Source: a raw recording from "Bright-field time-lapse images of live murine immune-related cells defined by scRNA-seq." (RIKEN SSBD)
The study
The depositors filmed single live mouse cells without labels, then isolated each with an automated cell picker and assigned its type by single-cell RNA sequencing. One set covers three cell lines (T cell, leukemia, hematopoietic progenitor), apparently imaged as a mixture (inferred from the file name); the other covers primary blood CD4+ T, CD8+ T and B cells.

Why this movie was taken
It is one of many recordings pairing a cell's appearance and behaviour with its sequenced type, not chosen for any event. The cell at the centre was typed as the hematopoietic progenitor line. Bright field, Nikon Ti2-E, 20x objective, one focal plane; grey levels are optical contrast and depend on focus, not a reporter. 30 frames, 1 min apart, 0 to 29 min. The field is 32 x 32 µm, enlarged 4x to 0.08 µm per pixel, with fixed contrast and no averaging, so fine detail is limited. The crop appears to be re-centred on the cell in each frame (inferred), so travel cannot be measured. No treatment is recorded; medium, temperature and substrate are unknown.

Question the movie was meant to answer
What do the shape, outline and internal texture of a cell of this type look like over half an hour, and do they change?

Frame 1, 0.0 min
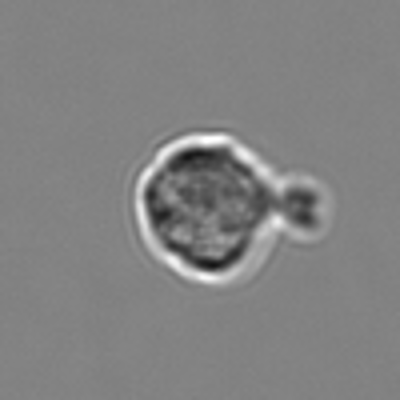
This is a single living cell from a mouse hematopoietic progenitor line. Such cells are precursors of blood that normally grow in suspension, with a large nucleus, a thin rim of cytoplasm and an actomyosin cortex under the plasma membrane. Cortical tension rounds the cell up. Where actin polymerises, the membrane is pushed outward, and where the cortex weakens or detaches, internal pressure can inflate a bleb. The recording asks how much this surface and the cell's interior change over half an hour without any known stimulus.

The cell starts out intact but polarised rather than simply round. Its body is about 11 µm across, with a continuous, slightly angular margin and a mottled interior in which nucleus and organelles cannot be separated without a label. On one side the body tapers into a narrow neck carrying a dense knob of about 3–4 µm. Next to the neck, a pale, smooth margin lacks the interior's granularity, as expected of a thin actin-rich lamella or a fresh bleb.

The knob could be a uropod-like tail, a constricted bleb, or a fragment or small particle stuck to the cell. The taper of the body toward it favours a real connection, but only its later behaviour can decide.

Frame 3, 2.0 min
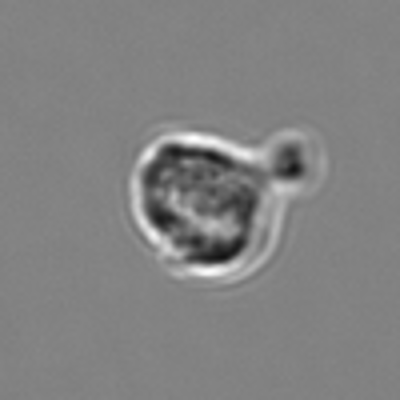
The cell is actively remodelling its surface. Its margin first draws into flatter facets with corners, as an uneven pull of the actomyosin cortex would produce. By 2 min the pale margin beside the neck, narrow a minute earlier, has spread into a smooth crescent about 2 µm wide with its own thin outer edge, and a smaller pale fringe has appeared on the opposite lower flank. The granular cytoplasm stays behind a distinct inner boundary, so organelles are excluded from the crescent. That fits either an actin-driven lamella or a broad, shallow bleb. Frames a minute apart are too sparse to tell which.

The knob swings by about 26° between 1 and 2 min, and the mottled interior turns by nearly the same amount, about 24°, so most of the swing is probably the whole cell turning rather than the knob moving over its surface. Knob and body turning together, with the body's taper still pointing at the knob, strengthens the case for a real connection and makes a loosely resting particle unlikely, though a firmly stuck fragment remains possible. The change in interior texture is therefore mostly rotation, with focus perhaps adding to it.

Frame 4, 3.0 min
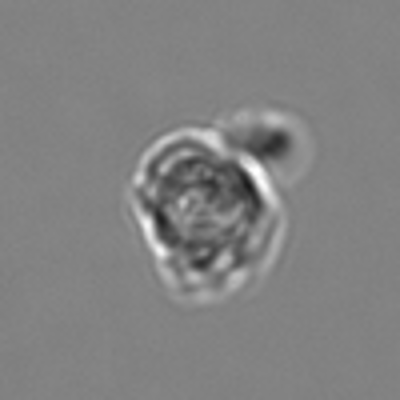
The cell now pushes out at several sites at once, so its surface activity is not confined to the neck. Within a minute, a smooth cap about 2 µm deep has formed on the flank where the margin was a single tight edge. An inner arc separates it from the granular body, as a bleb would leave if membrane lifted off the old cortex, though a curved lamella could look similar. The opposite lower end extends by 2–3 µm into an uneven, lobed fringe, more like ruffles or several small blebs. The flanks between stay straight and sharp, probably where the cortex remains taut. The earlier crescent persists, but its outline is more angular.

The knob swings a further 25° or so and blurs, so it has probably moved out of the focal plane. The body's long taper is gone, but a dark band still reaches a notch in the margin, leaving a short stalk or a stuck fragment possible. The changed interior texture may partly reflect rotation or focus.

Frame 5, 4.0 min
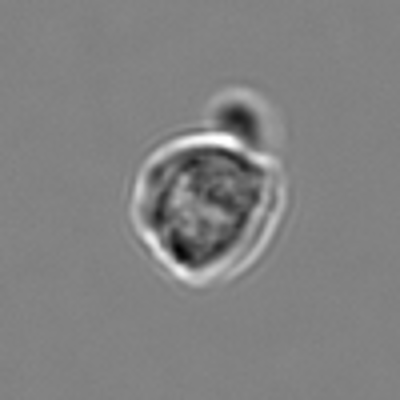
The cell pulls back its lobed lower end and becomes more compact, but keeps its smooth, organelle-poor zones. The lobed fringe is gone, replaced by a tight, blunt point, and the body shortens from about 14 to 12 µm while its width hardly changes. This reversal within a minute fits blebs being recovered as actin and myosin reassemble beneath the membrane, which takes one to two minutes in other cells (PMC4632591), though withdrawn ruffles could look similar.

The cap that rose a minute ago has not been lost. A smooth zone about 1.5 µm deep, still marked off by an inner arc, now lies farther round the flank, away from the knob, and the knob itself has swung about 20° in the same sense. A turn of the whole cell would carry both together, while granular cytoplasm now lies against the margin where the cap was. The crescent on the other side also persists, thinner, and reaches up toward the knob.

The knob, still blurred, abuts a shallow dip, but an unbroken margin now passes beneath it. This weakens the case for a stalk, although one could lie outside the focal plane.

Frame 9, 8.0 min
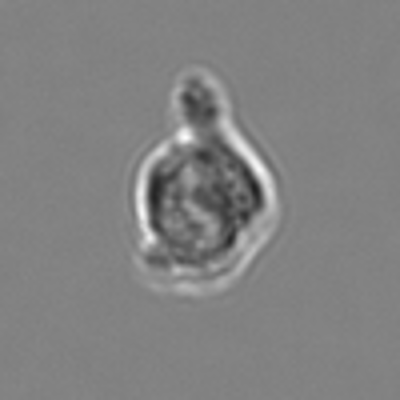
The cell first widens its smooth crescent, then draws its granular body round inside it, and finally polarises along a clear axis. At 5 min the crescent opens into a double-edged band 1–2 µm wide, sweeping from the knob's base right round the flank to the lower end. A bright, continuous inner boundary keeps the granular cytoplasm out of it. The band persists at 6 min around a granular body that has become nearly round, as renewed cortical tension would make it. An actin-rich lamella spread under or around the body would look like this; a broad bleb could too, but would have to stay unfilled for longer than blebs usually do in other cells.

At 7 min the crescent's inner boundary breaks into patches, small bumps break out on the opposite flank and lower end, and the knob widens into an ill-defined double protrusion. A minute later the body tapers into a neck about 2 µm wide, with the knob in focus beyond it, while the smooth fringe, about 2 µm deep, lies over the lower end facing away from the tail.

The body's margin now runs onto the knob and dark cytoplasm appears to fill the neck, so the doubt I raised about a stalk at 4 min probably reflected focus. A contractile, uropod-like tail facing an actin-rich or blebbing front fits best, as in motile leukocytes. A constricted bleb remains possible, and migration itself cannot be tested here.

The knob shifts only about 25° over these four minutes, slower than before, perhaps because the axis is steadying.

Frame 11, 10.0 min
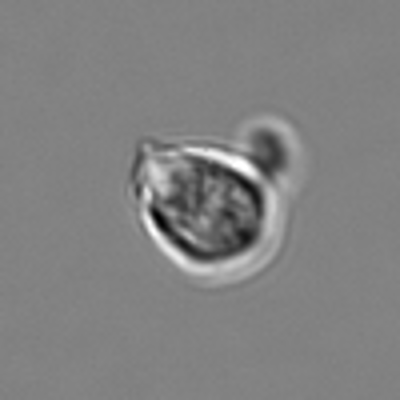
The cell loses the tail-opposite-front arrangement and starts protruding from a new site. At 9 min renewed cortical tension probably draws the body nearly round. The lobed part of the lower fringe disappears and the neck shrinks to a small dark corner beneath the knob. By 10 min the body is an oval about 14 by 10 µm. At one end a pale, organelle-poor zone has pushed into an angular, folded tip. Its corners suit an actin-driven ruffle better than a pressure-inflated bleb. The margin at this end was already interrupted at 9 min, perhaps where the cortex was giving way.

The knob blurs out of focus and swings about 50° in two minutes, so the axis was not steadying as I suggested at 8 min. The remaining crescent does not turn with it, so rigid rotation within the image plane is insufficient. Tilting, or a tail sliding as the cortex flows, could explain this. The knob sits closer to the body, but tilt could foreshorten it, and no neck is visible now.

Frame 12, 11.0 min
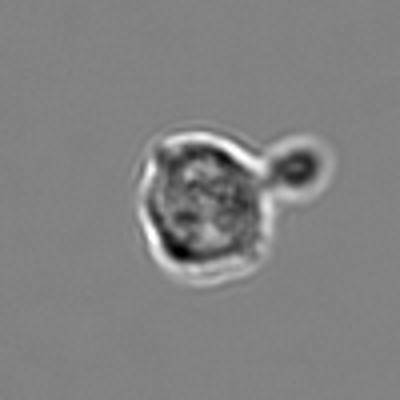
The cell takes back its newest protrusion and shows its tail again. The folded, organelle-poor tip of 10 min has gone within a minute, leaving only a small notch in the margin, and the body shortens to about 12 by 10 µm. Such quick loss fits an unstable ruffle whose actin is disassembled or drawn in by the cortex, though a bleb could retract as fast. Opposite the old tip, the pale crescent thins along the flank, while a double-edged fringe persists at the lower end beside small new bumps, so weak spots or actin growth probably remain there.

The knob returns to focus about 1 µm farther out, having swung roughly another 20°. The margin opens at its base, and a grey neck 1–2 µm wide joins it to the body. This supports tilt, rather than resorption, as the reason the neck was missing at 10 min. It also favours a persistent cell extension, uropod-like or a constricted bleb, over a stuck fragment.

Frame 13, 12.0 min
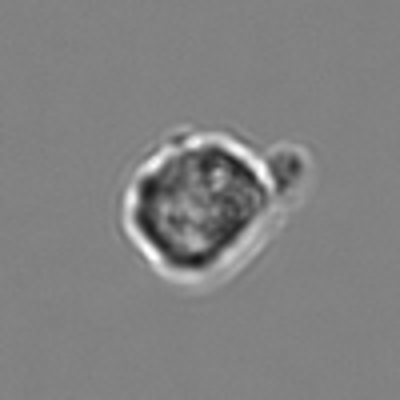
The cell tightens into a compact, faceted body about 12 µm across and moves its broad protrusion closer to the tail. The double-edged fringe at the lower end has narrowed there. A smooth, organelle-free band about 2 µm deep now runs along the flank up to the knob's base, where small bumps stood a minute ago. Fresh actin-driven spreading or a shallow bleb could produce this. The knob keeps almost the same bearing, so in-plane rotation of the whole cell cannot explain the shift.

Near the notch left by the withdrawn tip, a bump 1–2 µm wide now sits outside the margin, probably a small bleb or a remnant of that tip. The straight flanks suggest uneven cortical tension.

The knob sits slightly closer to the body and looks smaller, fainter and uneven, and a sharp margin again separates them. Tilt or defocus hid the neck before and could do so again; partial retraction is also possible.

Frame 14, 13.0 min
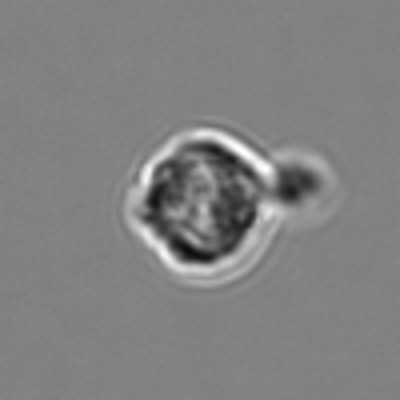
The cell shows its tail connection again and spreads its smooth margin along the flank beside it. The body's outline opens at the knob's base, where a grey neck 1–2 µm wide runs into a denser, broader knob. Because the neck reappears within a minute, the partial retraction I allowed at 12 min is less likely than tilt or defocus. The knob is still blurred, so its apparent growth is not firm evidence that cytoplasm is flowing into it.

The organelle-free band bows into a continuous crescent about 2 µm deep, from the knob's base around to the lower end, while the granular body inside it becomes rounder. Internal pressure lifting the membrane off a contracting cortex could do this, as could a curved actin-rich lamella.

Opposite the tail, the margin breaks and a small pale cap appears, with dark cytoplasm reaching into the gap, probably a new bleb or ruffle. The earlier bump on the upper flank is gone. The knob turned only about 10°, in the opposite sense, so simple in-plane rotation cannot have carried that bump here.

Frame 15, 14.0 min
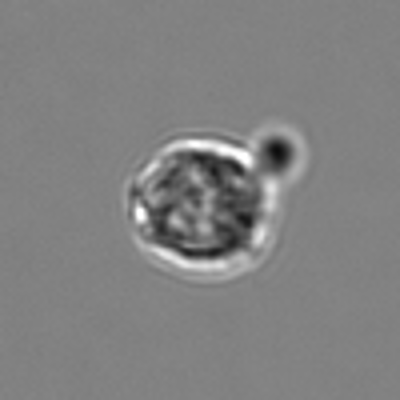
The whole cell appears to turn in the image plane, by roughly 15–30°, while taking in part of its smooth protrusions. The knob swings about 20–25°, and the straight flanks and the curved line inside the lower body tilt in the same sense, so here rotation explains most of the swing without the tail sliding along the cortex. What drives it, cortical contraction or fluid motion, cannot be told.

Beside the tail, the crescent's inner boundary has broken up and grey cytoplasm reaches toward the thin outer edge. This would fit a bleb being refilled as the old cortex beneath it disassembles, though a collapsing lamella is possible. Opposite the tail, cytoplasm has filled out toward the new cap's edge, leaving a small bright pocket and a dark break in the margin. The body is now about 11–12 µm across.

The knob looks rounder and more compact, probably partly from tilt or defocus. The margin remains open at its base, with a short grey bridge supporting continuity.

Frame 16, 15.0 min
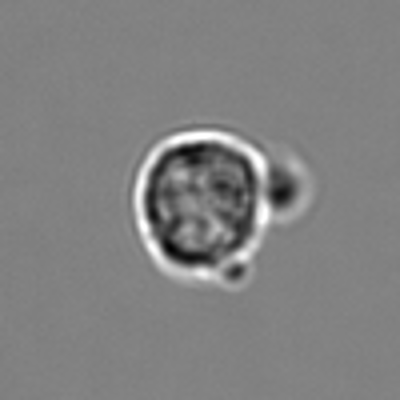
The cell rounds up again, losing its broad smooth protrusions, while a small separate bud appears at its lower end. The crescent beside the tail and the pocketed cap opposite are gone, and granular cytoplasm sits close behind a nearly continuous margin around a body about 11 by 12 µm. This fits completion of the refilling suggested at 14 min, probably with cortex reassembling and contracting under the membrane, although a focus change may exaggerate the uniform rim.

The knob swings back by about 25°, undoing the turn of the previous minute, and blurs. The margin fades at its base without clearly opening, so its neck is again unresolved, probably because of tilt or defocus.

The bud, about 2 µm across with a dark centre, sits near where the crescent's lower end would lie if the cell turned back with the knob. Local cortical weakness as tension rises could push out a bleb, or the retracting crescent could leave a remnant. A bright line separates it from the body, so an attached particle is also possible.

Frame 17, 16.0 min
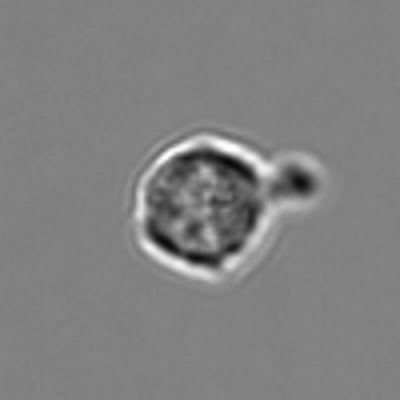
The cell draws its margin taut into facets, takes back the small bud and extends its tail. The rounded outline of 15 min has become a polygon of straight flanks and blunt corners, with little change in overall size, as uneven cortical tension would produce. Where the bud sat there is now only a corner. Its loss within a minute favours a small bleb or crescent remnant drawn back in over an attached particle, although detachment or movement out of focus remains possible. A faint, organelle-free fringe about 1 µm wide runs from there toward the tail, perhaps a new thin lamella or the bud's membrane spreading flat.

The knob lies roughly 1 µm farther out at nearly the same bearing, so its swing has paused. The margin opens into a grey neck about 2 µm wide, and the knob's dark content stretches back toward it. Continuity with the body is supported again; true elongation and tilting into the image plane could both contribute.

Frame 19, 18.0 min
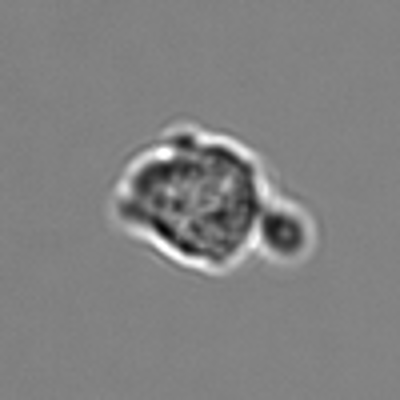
The cell polarises again, pushing a thin front out roughly opposite its tail. At 17 min the body becomes smoother and rounder, about 10 by 11 µm, and a faint sheet with wavy internal lines reaches 3–4 µm beyond the margin. Its folds fit an actin-driven, ruffling lamella much better than a smooth, pressure-inflated bleb. By 18 min the sheet is gone and dark cytoplasm fills a blunt point on that side. The cell has probably drawn the sheet in while cytoplasm advanced behind it. A new 2–3 µm bump with dark content on the upper flank could be a filled bleb or a ruffle.

The tail is clearly continuous at 17 min, with a neck 2–3 µm wide. Its knob then becomes rounder and the neck narrows, possibly by constriction, though tilt could contribute. Between 17 and 18 min the tail and the protruding end shift about 30° in the same sense, so the whole cell probably turned with its axis preserved.

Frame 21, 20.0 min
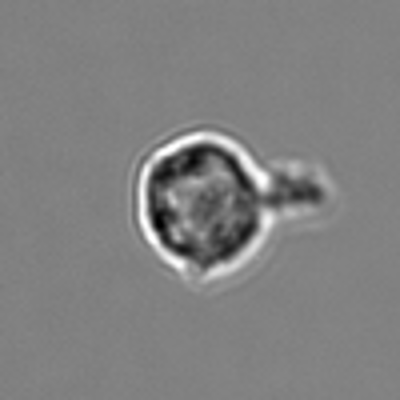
The cell gives up its front again and rounds up, but keeps and stretches its tail. At 19 min it is still polarised: the body is about 14 µm long, with a small, dark-filled tip opposite the tail, and the upper bump has merged into a broad apex with a pale cap. A minute later both are gone and the margin is smooth around a body about 10.5 by 11.5 µm, as expected if cortical tension rose over most of the surface. A notch with a pale nub at the lower end is probably a new bleb or ruffle, since the tail's roughly 15° swing in that minute is too small to have carried the old tip there.

The compact knob becomes an uneven dark strand about 5 µm long, flanked by paler material and continuous with the body. This change argues against a rigid particle and weakens the case for a simple spherical bleb. A deformable, uropod-like tail fits better, although tilting into side view could account for part of its length.

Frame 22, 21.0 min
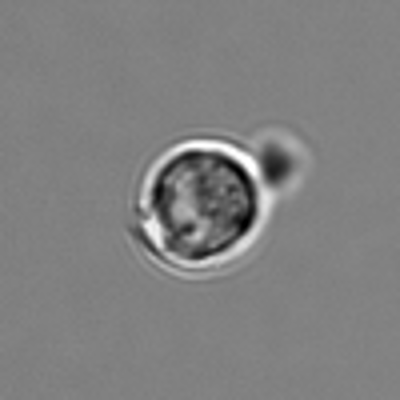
The cell tightens into an almost circular body about 10 µm across and starts a new, small protrusion opposite its tail. The angular apex and the lower notch have smoothed away, as rising cortical tension would produce. On the flank facing away from the tail, the margin breaks around a bright, organelle-free pocket with a thin dark edge outside it. Membrane lifting off the cortex as a shallow bleb, or a thin actin-rich fold, could explain this. It is probably a new site: the tail swings about 25° one way, whereas the old notch would have had to move some 65° the other way.

The 5 µm strand is replaced by a blurred, rounded knob close to the body, with no neck resolved. The tail has probably tilted out of focus, so the length seen at 20 min partly reflected a side view, although some retraction is possible. The interior now shows fine granules beside a smoother pale area, which rotation or focus could equally reveal.

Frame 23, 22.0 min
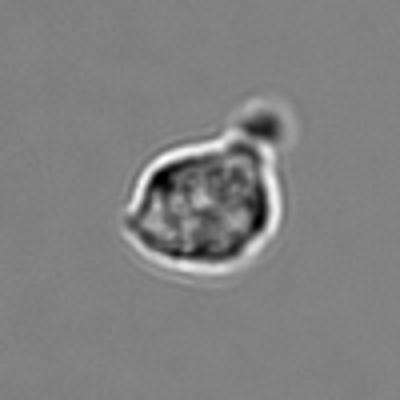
The cell breaks its roundness again, drawing into two corners, one at the new protrusion and one beneath the tail. The bright, organelle-free pocket of 21 min is gone. In its place the body tapers to a blunt tip with pale grey cytoplasm reaching into it and a small dark gap left in the margin, so the body lengthens from about 10 to 12 µm. Cytoplasm has probably refilled a shallow bleb, though a folded lamella overtaken by the advancing body would look similar.

Beneath the knob, the margin rises into a shoulder 2–3 µm wide with dark cytoplasm inside, and the knob sits about 1 µm farther from the body's centre. This suggests the tail's base is being rebuilt or pulled, but the knob is still blurred and a margin crosses below it, so continuity is unresolved.

The tail swings about 25° while the tip shifts slightly the opposite way, so they no longer face each other directly. Rigid in-plane rotation cannot explain that; local reshaping or tilt must contribute. The straighter flanks suggest uneven cortical tension.

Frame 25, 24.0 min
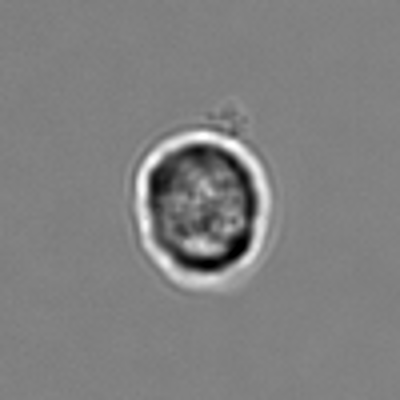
The cell takes back both corners and rounds into a smooth oval, while its tail fades sharply. By 23 min the tail-opposite tip is only a corner with a gap in the margin, and the shoulder beneath the tail has flattened. By 24 min both are gone and the body measures about 11 by 13 µm, as expected if the cortex tightened over most of the surface. A faint fringe at the lower end may be a new thin ruffle or bleb.

At 23 min the tail is a pale lobe about 5 by 3.5 µm, with a thin, sharp outline and fine granules inside, set against the body. An unlabelled lobe looks like this when the focal plane passes through it, so its paleness need not mean that it lost contents. A minute later only fine granular specks remain, about 25° around the body. Part of the lobe may still be near focus, or it may have tilted over the body or been partly resorbed.

The body's thick bright margin crosses the base even when the lobe is sharp. The body's edge is not in the lobe's plane there, so its halo could hide a neck, but a pinched-off bleb or stuck fragment is possible again.

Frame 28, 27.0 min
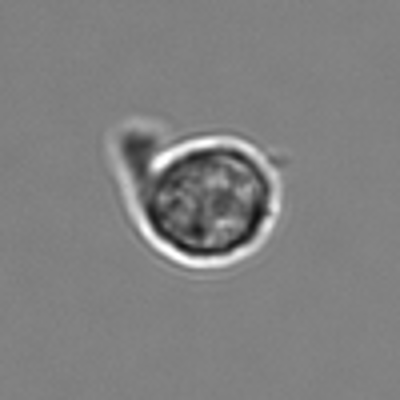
The cell rebuilds its tail-opposite-front axis, then drops the front and keeps the tail. At 25 min the body is a blunt triangle with a gap in the margin at one corner and a pale bud about 2 µm wide at another, probably a small bleb. The faint specks have jumped about 50° around the body in one minute, the largest such swing so far; whether the body turned with them is unclear. By 26 min the bud is gone. A dense knob stands out at one end, while dark cytoplasm fills an uneven tip roughly opposite. A minute later that tip has withdrawn and the body is nearly round, about 10–11 µm across, as strong cortical tension would make it.

The tail now projects 4–5 µm, and the body's margin runs smoothly onto one side, with dark content reaching through a neck about 2 µm wide. This makes the pinched-off bleb or stuck fragment I reopened at 24 min unlikely, and a deformable, uropod-like tail fits best. The faint specks at 24–25 min were probably this tail in a different focal position, since the knob returns at full contrast about 10° from their 25 min bearing, but they could be separate: a small dark wisp now sits on the opposite flank.

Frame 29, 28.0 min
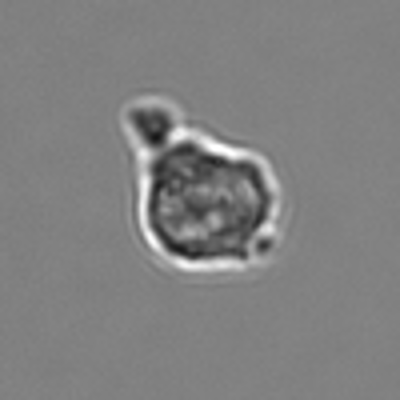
The cell gives up its roundness and restores a tail-opposite-protrusion axis. The nearly circular margin of 27 min becomes a polygon, with a shallow dip between a shoulder at the tail's base and a corner beyond it. The body stays about 10–11 µm across, so uneven cortical tension probably reshapes it without much spreading.

Roughly opposite the tail, a bud about 2 µm across with a dark centre now stands outside the margin, separated by a pale band. It appears close to where the small dark nick in the margin would lie after a turn matching the tail's roughly 20° swing, so a bleb at a weak cortical site is likely. The wisp seen at 27 min has gone. It lay too far away for that turn to make it the bud, though a drifting particle remains possible.

The tail's knob sharpens, and its margin still runs onto the body. A grey band now separates the knob's dark content from the cytoplasm, so the neck may be constricting, or tilt may have changed its contrast.

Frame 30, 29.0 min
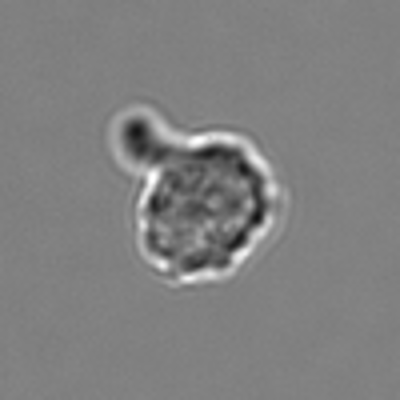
The cell rounds up once more, taking back its bud but keeping its tail, so the tail-opposite-protrusion axis is lost within a minute. A straight, tight margin now lies where the bud stood. A small bleb recovered by a reassembling cortex would explain this, though loss of a loose particle or tilt cannot be excluded. The body is about 10–11 µm across, but its edge is finely scalloped, with a small break at the lower end, so cortical tension is probably still uneven.

The knob is blurred, yet dark content now runs from it through a neck about 2 µm wide into the body. The constriction I suggested at 28 min has therefore not progressed; tilt probably caused the grey band.

Over the half hour, this progenitor repeatedly switches between rounding and protrusion around a persistent, probably uropod-like tail. Most protrusions lasted only minutes, but a smooth crescent stayed along one side until about 14 min. Neither division nor overall spreading is seen; the internal texture changes, but rotation and focus prevent attributing this to organelle movement.

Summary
This hematopoietic progenitor's shape probably reflects a balance between a contractile actomyosin cortex, which rounds the body, and internal pressure or actin growth, which pushes membrane out. None of these was labelled, so the mechanism is inferred from shape. The cell begins as a slightly angular body about 11 µm across with a necked knob (0 min). A smooth, organelle-poor crescent spreads by 2 min, is double-edged and most extensive at 5–6 min, and stays on one side of the cell until it is refilled at 14–15 min. The granular body is nearly round at 6 min, inside this crescent, and again at 15, 21 and 27 min. Other protrusions are short-lived: a lobed fringe at 3 min, a folded tip at 10 min, a wavy sheet at 17 min and a bright pocket at 21 min. Most of these are gone or refilled within one to three minutes. The knob swings back and forth around the body, through more than 160° in all, and often blurs, but a neck with dark content is seen again at 8, 17, 27 and 29 min, so it is probably a persistent, uropod-like tail. The cell neither divides nor spreads overall.

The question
The movie answers this partly. Shape and outline clearly change: the body is mostly 10–12 µm across, reaching about 14 µm when drawn out, and alternates between round (15, 21 min), protruding (10, 17 min) and faceted or scalloped (16, 29 min). A knob recurs, most clearly joined to the body at 0 and 29 min, though it nearly vanished at 24 min, probably in part because it lay near the focal plane. The interior stays mottled, with fine granules beside a smoother area at 21 min. Some of its change is the whole cell turning (2, 14 min); whether its organelles rearrange is unanswered, because tilt and focus also alter texture in a single plane. One cell cannot show what is typical of the type. Three other recordings of this line also show facets and small protrusions but no persistent knob, and neither do two of the T cell line, so the tail is a feature of this cell rather than a mark of the type.

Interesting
1. The tail outlasts the fronts. Protrusions come and go while the knob recurs, which could mean a stable rear without a stable front. Cultured human CD34+ progenitors do form uropods carrying CD44 and moesin (PMC2794375). I am moderately confident that it is one continuous extension; a constricted bleb remains possible. Staining uropod proteins (CD44, phosphorylated ERM) and myosin, with z-stacks, would test this.

2. The smooth crescent lies outside a distinct inner boundary (2, 5–6, 13 min), which is later crossed by cytoplasm (14 min). Blebs elsewhere expand in 10–30 s and retract over 1–2 min (PMC4632591), so a crescent lasting about 12 min is too long for one bleb; a thin actin-rich lamella or a series of blebs at one site fits better. The wavy sheet at 17 min suggests actin-driven ruffling. My confidence is low to moderate. Imaging membrane and F-actin every few seconds, with Arp2/3 or myosin inhibited separately, would separate them.

3. The knob's bearing changes repeatedly, sometimes with the body's interior (2, 14 min). Yet between 2 and 13 min the crescent stays on the same side while the knob swings about 70° one way and back again. The crescent may be anchored to the dish while the body turns, or the tail may slide with cortical flow; tilt or medium movement could also contribute, so my confidence is low. Tracking surface beads and the nucleus in 3D, with the contact to the dish imaged at the same time, would help.

